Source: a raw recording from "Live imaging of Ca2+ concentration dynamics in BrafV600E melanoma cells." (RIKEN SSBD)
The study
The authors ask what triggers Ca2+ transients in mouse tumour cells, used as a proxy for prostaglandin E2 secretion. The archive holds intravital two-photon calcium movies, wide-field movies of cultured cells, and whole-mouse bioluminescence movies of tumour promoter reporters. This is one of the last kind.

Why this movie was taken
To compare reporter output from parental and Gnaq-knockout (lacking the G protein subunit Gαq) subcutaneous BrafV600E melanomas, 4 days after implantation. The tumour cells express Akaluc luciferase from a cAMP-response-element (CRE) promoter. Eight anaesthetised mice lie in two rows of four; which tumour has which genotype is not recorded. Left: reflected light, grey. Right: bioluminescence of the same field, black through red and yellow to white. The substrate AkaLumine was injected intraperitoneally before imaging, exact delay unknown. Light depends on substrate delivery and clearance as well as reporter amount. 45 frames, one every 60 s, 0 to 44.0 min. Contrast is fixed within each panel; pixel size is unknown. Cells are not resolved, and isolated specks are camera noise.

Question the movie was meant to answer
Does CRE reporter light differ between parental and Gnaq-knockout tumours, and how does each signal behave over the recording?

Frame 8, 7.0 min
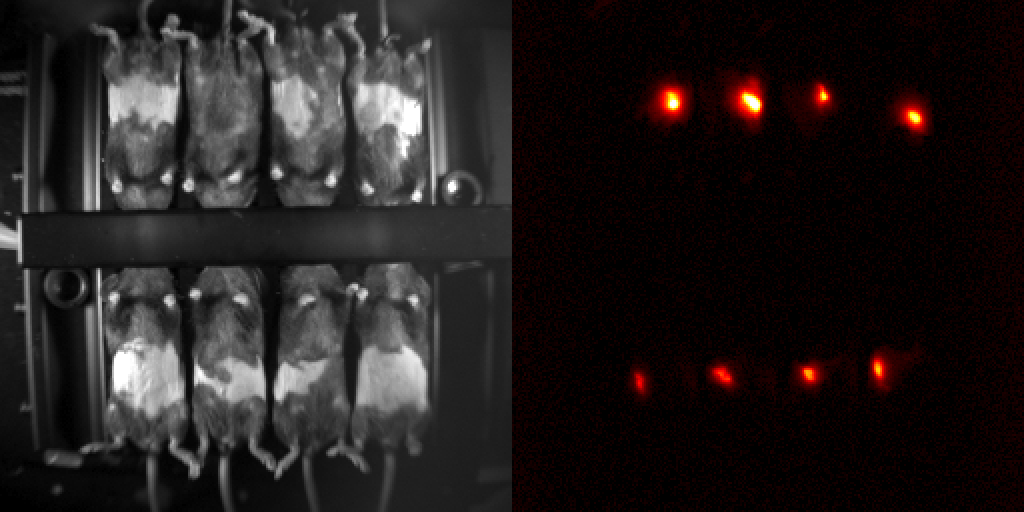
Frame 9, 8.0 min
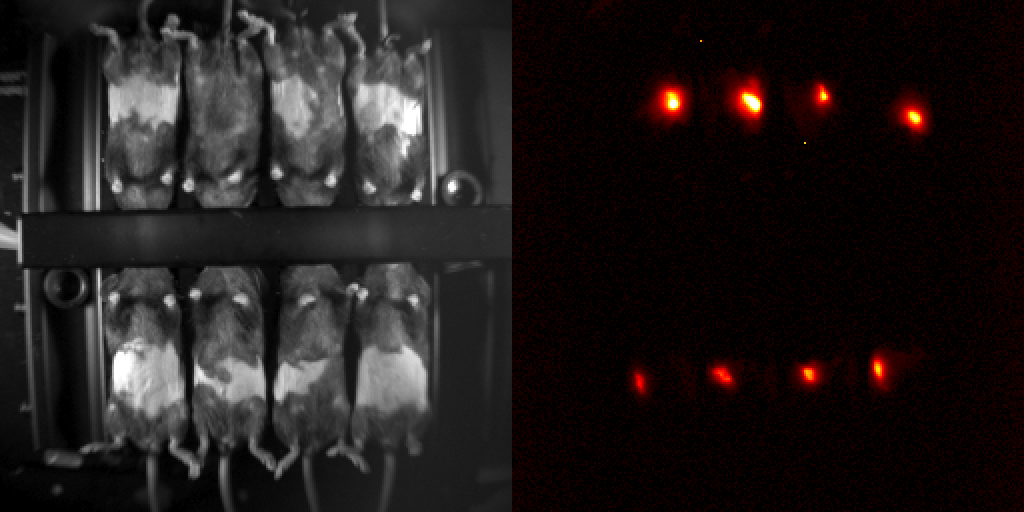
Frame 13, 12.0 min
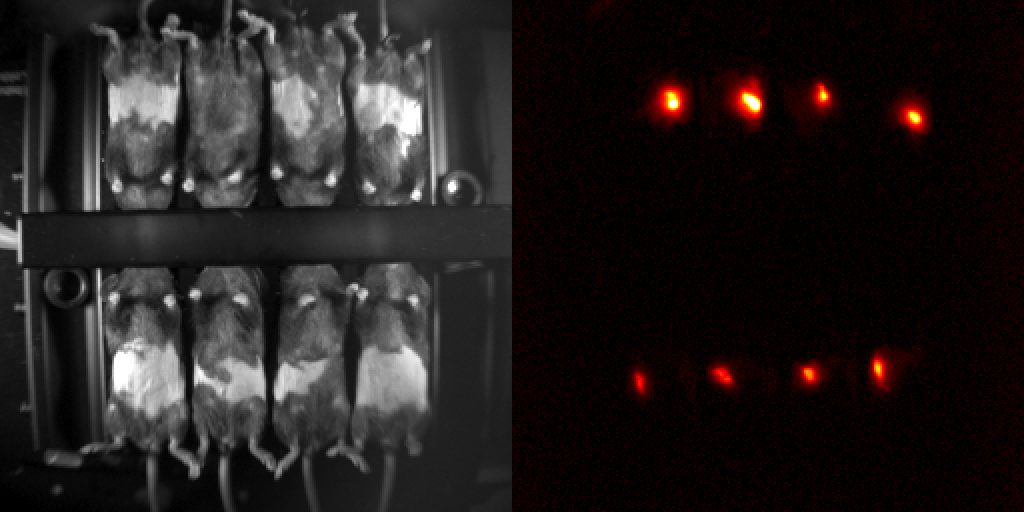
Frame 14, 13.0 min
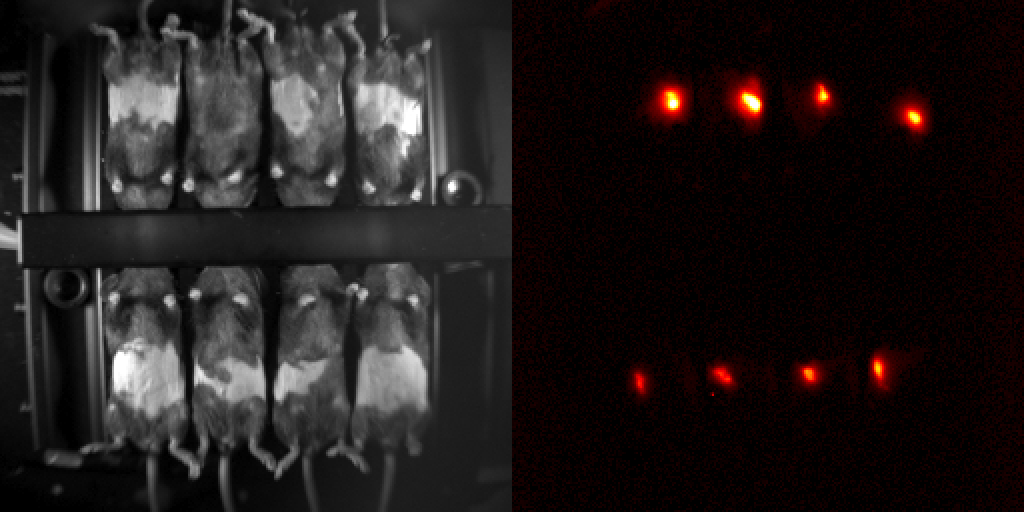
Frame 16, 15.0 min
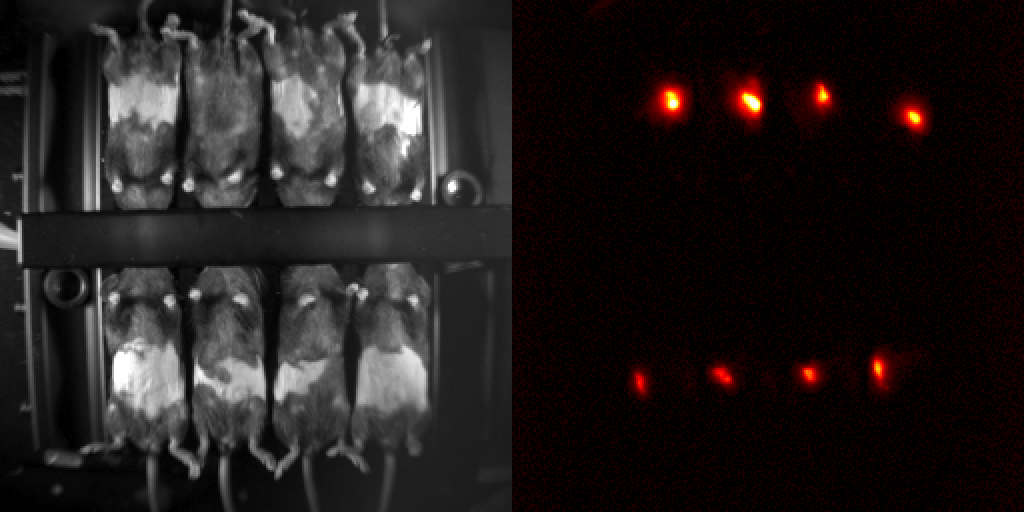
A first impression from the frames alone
One tumour keeps brightening to about 29 min, mainly in its surrounds, while the others fade. Seen: the third tumour starts among the faintest and nearly doubles its light from 7 to 29 min. Its core changes little, while the focus broadens and gains a tailward extension. It passes the far-end tumour near 23 min and then loses only about 15%. Its neighbours peaked at 8 to 14 min. Established: uptake of a blood-borne substrate is slower in poorly vascularised tissue, and in another model day-3 subcutaneous tumours peaked at about 26 min and vascularised ones at about 10 (PMC2910476). Inference: the core is well supplied and a poorly perfused rim fills by diffusion. Alternatives are a substrate depot leaking in from misplaced injection or skin, or new Akaluc made in peripheral cells where host and tumour meet. A ranking made at one time point would misplace this tumour.

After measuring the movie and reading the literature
One tumour lights up in two stages
In one of sixteen mouse tumours filmed for 44 minutes, a tiny bright point lit up within minutes like its neighbours while the wider tumour around it brightened until about half an hour, perhaps because the light-producing chemical reached and left that part slowly.

The cause is untested: vessels were not imaged, genotype is unknown, and one tumour carries the main effect. What is seen is firm.

Light from a whole-animal reporter depends on the luciferase made and on how substrate arrives and leaves. In this recording seven of eight tumours peak at 8-14 min and then fade. The third tumour of the brighter row rises 1.8-fold between 7 and 29 min and is only 16% lower at 44 min, overtaking the far-end tumour at 22 min.

The rise is uneven. The first-lit point reaches half its maximum at 2 min and peaks near 10 min, while its surround more than doubles and the area above half-maximum triples. No pixel saturates. This mouse slid by 0.7-0.85 pixel; correcting that preserves the broadening but leaves the core with only a shallow dip, so I no longer stress its fading. The tailward spur is present from the start and grows like the rest. The 29-min peak is a one-frame bump on a plateau. Scatter in tissue mixes core with surround in each image but would not by itself give them different timing.

Over the two 44-min movies, this dominant late surround occurs in 1 of 16 tumours. Two others show a small late patch beside a prompt focus; one of these steps up abruptly and may reflect a twitch, and a very dim fourth is unclear. Surround-to-core light rises in eleven of sixteen and falls in five, so there is no universal rule.

The prompt core suggests that substrate reached this animal's circulation on time. Comparing the same annulus in each tumour, a simple exchange model gives washout of 0.027 per minute here and 0.094-0.436 in the other seven. I infer a promptly exchanging point overlapping a slowly exchanging region, with about 55% confidence. The model fits the core poorly. Filling from the core, once optical bleed is allowed, fits nearly as well (4.3% against 3.4%) but peaks too late and shows no steady outward delay, so it stays a serious rival. A local substrate depot is possible; new enzyme is unlikely.

The nearest opened paper, PMC2910476, reports day-3 tumours peaking at about 26 min with D-luciferin, suggests immature vessels, and warns against fixed-time readings. AkaLuc kinetics also changed by day 3 in cell-therapy mice. What remains as new is the split inside one tumour. The source paper was not found, and nothing here bears on Gq signalling. This is a recognised confounder with modest added spatial detail.

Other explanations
1. Filling from the core by diffusion (the reader's detail), about 18%. Raised: filling plus optical bleed from the core fits the left surround with rms 4.3% against 3.4% for independent slow exchange, although it peaks at 43 min instead of 29; filling alone is 6.3% at best. Against: half-rise time climbs only to 3-4 px (2.1 to 8.3 min), then stays at 6-8 min out to 11 px; the late component is a blob over and left of the core, not a ring; at an assumed mouse width of about 3 cm the distances are millimetres, slow for diffusion. Blur prevents exclusion.

2. Local or subcutaneous substrate depot, about 14%. For: subcutaneous AkaLumine gives a sustained plateau (PMC8803776). Against: prompt core. A depot without enzyme would be dark, so it is not testable here.

3. Local light limits (low-Km enzyme saturation, inactivation, oxygen or ATP) holding the core down, about 6% alone. They do not explain the late surround.

4. Posture, drift or display, about 4% for the main effect. Registration and absence of saturation leave it. Rolling or depth change of the skin cannot be fully tested.

5. New Akaluc synthesis, about 3%. The surround more than doubles in 22 min and then declines. Untested.

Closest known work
NEAREST: PMC2910476 (opened). Subcutaneous tumours given subcutaneous D-luciferin peaked at a mean 26.3 min on day 3 and about 10 min from day 10; the authors suggest immature vessels and warn about fixed-time readings. Same: late peak in a very young tumour and the ranking problem. Differs: D-luciferin and route, whole-tumour region only. Left as new: the core/surround split in 1 of 16 tumours.

PMC8803776 (opened): AkaLuc cells after intraperitoneal AkaLumine peak near 5 min on day 0, but flux increases over time when imaged from day 3. Differs: stromal cells given by tail vein, no regional analysis.

PMC4911627 (opened): AkaLumine-HCl serum half-life about 40 min, glow-type emission; day-4 subcutaneous tumours read at 15 min. No regional kinetics.

PMC3427339 (opened in part): light time courses report loss of perfusion after a vascular disrupting agent. Differs: drug-induced.

PMC3723249 (abstract only): hypoxia lowers bioluminescence; hypoperfusion was also tested.

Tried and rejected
- Drift as the cause: registration left the main effect but removed the spur's distinctiveness and weakened the core's fade.
- Saturation: none in T3.
- Scattered T2 light: T2 fades while T3 rises; haze is about 0.1% of display range.
- Haze as an input marker for mouse 3: dropped, it follows T2.
- Exact 29-min peak: partly a one-frame bump.
- Two components as proof of uniqueness: dropped, other tumours also gain from two.
- My earlier statement that a core-filling fit is clearly worse: withdrawn.
- My earlier five- to twenty-fold washout contrast compared unlike regions; replaced by annulus against annulus.
- Outward wave: no steady radial delay beyond 4 px.
- Gq effect: not testable, genotype not recorded.
- Raw data: each frame is a projection of light scattered through tissue, rescaled to 8 bits with fixed contrast. Scatter blurs core and surround together and cannot by itself make their timing differ. It does make core and annulus mixtures. Three-frame despeckling and smoothing cannot produce a 20-min delay.

